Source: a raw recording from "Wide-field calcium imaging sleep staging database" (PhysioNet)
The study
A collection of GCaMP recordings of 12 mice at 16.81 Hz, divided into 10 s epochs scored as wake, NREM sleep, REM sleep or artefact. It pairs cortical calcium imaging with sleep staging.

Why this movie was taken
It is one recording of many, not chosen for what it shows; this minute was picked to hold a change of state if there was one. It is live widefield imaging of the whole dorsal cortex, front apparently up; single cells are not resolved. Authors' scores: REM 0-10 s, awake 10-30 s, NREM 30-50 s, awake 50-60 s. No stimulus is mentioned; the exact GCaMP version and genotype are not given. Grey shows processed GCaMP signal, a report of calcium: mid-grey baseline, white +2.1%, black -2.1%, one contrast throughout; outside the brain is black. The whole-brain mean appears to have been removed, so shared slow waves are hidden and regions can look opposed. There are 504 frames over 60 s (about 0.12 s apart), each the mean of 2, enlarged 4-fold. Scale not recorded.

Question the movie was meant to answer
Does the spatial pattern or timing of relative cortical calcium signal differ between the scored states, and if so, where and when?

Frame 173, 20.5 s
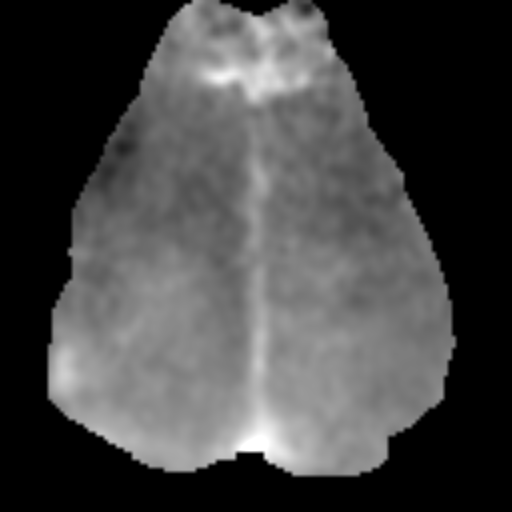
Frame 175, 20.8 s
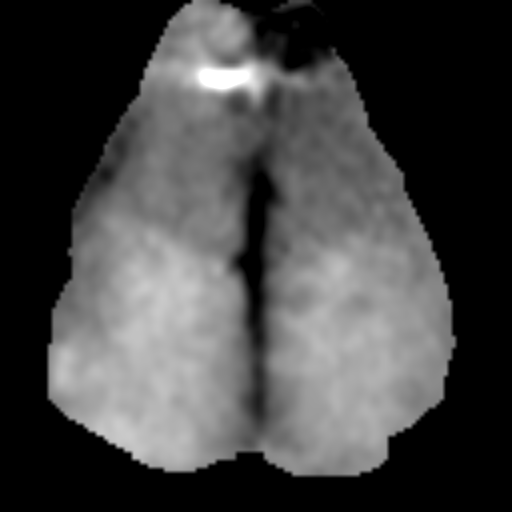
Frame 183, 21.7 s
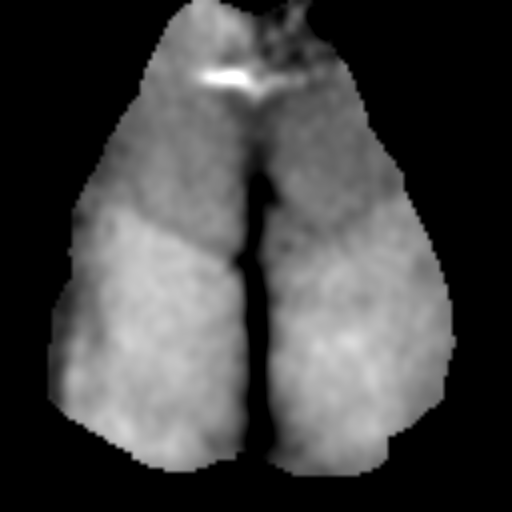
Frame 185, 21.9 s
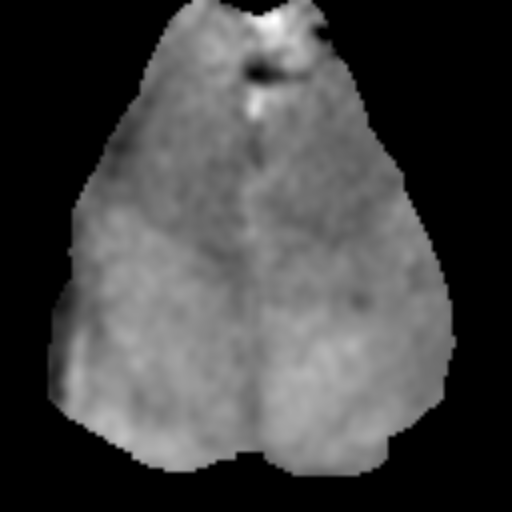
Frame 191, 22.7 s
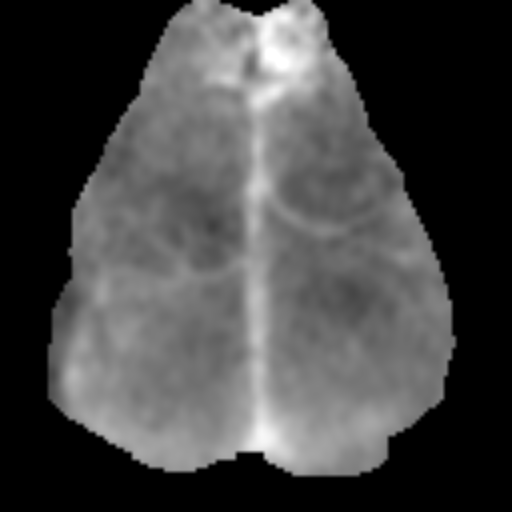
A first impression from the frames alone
The lasting change of regional map falls on the 20.6-22.7 s event inside scored wake, not on a scored state boundary. Seen: before about 17 s the sagittal sinus barely stands out, visual cortex is low on both sides, one medial-parietal region is raised and one lateral margin is bright. After the abrupt event at 20.6-21.9 s and the rebound at 22.7 s, the sinus is bright in most sampled frames, one or both olfactory bulbs are bright, visual cortex is mostly high, that lateral margin is often dark, and somatosensory-parietal dips begin within about 3 s. Nothing comparable marks 10, 30 or 50 s. Inference: either a movement or arousal event left the brain in a new position or blood state, or a burst reset the level of a hidden global calcium signal and was followed by a long quieter period. In either case, comparing REM (before) with NREM (after) is confounded by this event. A gradual change from 17 s and the partial return at 27.7 s count against a pure step.

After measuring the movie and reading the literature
Brain map leaves REM pattern before the burst
In one recording of one mouse the cortical brightness pattern of the REM period lasted about 7 seconds into scored waking and began to break up at about 16-17 s, so roughly half to two thirds of the lasting change came before the dramatic burst at 20.6-21.9 s; its cause could not be tested.

The causal tests this question needs - EEG, EMG, video, raw fluorescence, displacement - cannot be run on these processed movies. What can be settled is the order of events in one recording of one mouse.

Does the cortical map change with the scored state, or with the dramatic event at 20.6-21.9 s? The first reader put the lasting change inside scored wake and credited the event. The first half holds; the date is mostly wrong.

The REM-period map persists seven seconds into scored wake: 15.7-17.3 s still correlates 0.96 with 0-10 s, but 17.7-20.2 s only 0.19. The best single change point is 17.6 s, with or without the event. Visual cortex on both sides starts rising at about 16.4 s, with bootstrap limits of 14.9-17.6 s. Some 63% of the early-to-late change is reached before the event and 92% just after it; in core cortex it is nearer half before. The sinus only looks brighter because its neighbours dim.

Evidence against this dating is real. Over the whole movie, core cortex is fitted equally by a step at 17.4 s and one at the event. My first before/after test was contaminated by overlapping windows; the clean version puts the 17.6 s change at the 87th-95th percentile of ordinary fluctuations in size and the event at the 37th-55th. The 17.6 s change stands out by lasting, and even so the REM-like map nearly returns at 27.7 s. The parietal dips and the brighter right bulb belong after the event.

In 3 of 3 other REM-to-wake movies the REM map is lost 2.5-12.1 s after scored REM end, but my template favours late dates and one of the three is not above surrogates. Jolts left no exceptional offset in 11 of 11 cases in an awake mouse, but did in 3 of 3 in Ms11_fc10, so movement is not excluded.

I infer awakening, perhaps beginning at the 13.9 s jolt, with the event a later burst or artefact. Blood vessels constrict within seconds of waking from REM, and blood alone can shift fluorescence by about 1%, so calcium need not be the cause. Averaging of two frames and filter smear are too short to create the early ramp. Mean removal cannot create its date easily, but can decide which regions look raised or lowered and can darken the sinus in the event. The excerpt is one minute, chosen for a state change.

State-specific maps are known (PMC9653484), though visual cortex there is high in REM. What remains is a caution: REM-versus-NREM comparison here spans an awakening, and the first scored-wake epoch carries mostly a REM-like map.

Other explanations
1. First reader's: the 20.6 s burst or movement reset the map. For: a third to half of the change, the parietal dips and the bulb brightening follow it; core-cortex whole-movie fits tie. Against: 17.4 s wins in the 7-34 s and 10-27 s windows; the before/after difference across the event is ordinary (41st-55th percentile). Main cause about 12%; contributor likely.
2. Movement at 17.5-17.6 s shifted brain or optics. For: a 9 MAD jolt inside the ramp; margin and bulb change; Ms11_fc10 jolts leave offsets in 3 of 3 testable cases. Against: ramp starts precede 17.4 s in 95-100% of bootstraps, though one interval reaches 17.6; a crude displacement proxy explains only 4% of the change (gradients of the event map, not raw anatomy, so weak); the REM-like map briefly returns at 27.7 s; 0 of 11 jolts in Ms10_fc4. About 22%.
3. Residual haemodynamics after waking: compatible with the favoured account and not separable from it.
4. Slow drift, filtering or regression: about 6%. The event turns on within about 2 frames, so filter smear is too short to make a ramp a second before the jolt. Mean removal could still set which regions look up or down.

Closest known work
Nearest: PMC9653484 (passages opened). Same: cortex-wide calcium imaging in mice with the global signal removed, state-specific maps. Differs: retrosplenial/visual activity is high in REM there, while visual cortex is relatively low in this REM epoch, a disagreement I cannot resolve; passages read concern REM entry and microarousals. Left as new: only second-scale dating of the map's exit from REM, in one movie.
PMC7758068 (passages opened): arterioles and blood volume large in REM, constricting within seconds of waking. Same time scale; haemodynamics, not GCaMP maps.
PMC12459234 (passages opened): human EEG, awakening progresses front to back around movement onset. Regional staggering known; other species and signal.
PMC12119086 (passages opened): about 1% false fluorescence change at locomotion onset in GFP mice. Similar size; no sleep in passages read.

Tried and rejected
Rejected: the event as dominant change point; boundaries at 10, 30 and 50 s; lasting sinus brightening; duplicate frames. The 20 s boundary fits better than the event but worse than 17.4 s over 10-27 s (0.408), and ties in core cortex over the whole movie (0.422 against 0.421). Withdrawn: the 100th and 70th percentile figures of a check, whose windows overlapped the neighbouring event; replaced by a check. Withdrawn: the claim that jolts do not leave offsets, since Ms11_fc10 shows that they can. Slow-band power did not mark scored NREM. The right-bulb ramp was noisy and unused. Pre-to-mid change in core (0.360) exceeds all pre-period controls (maximum 0.175) but lies within the late range (maximum 0.379). True displacement and cause were not testable.

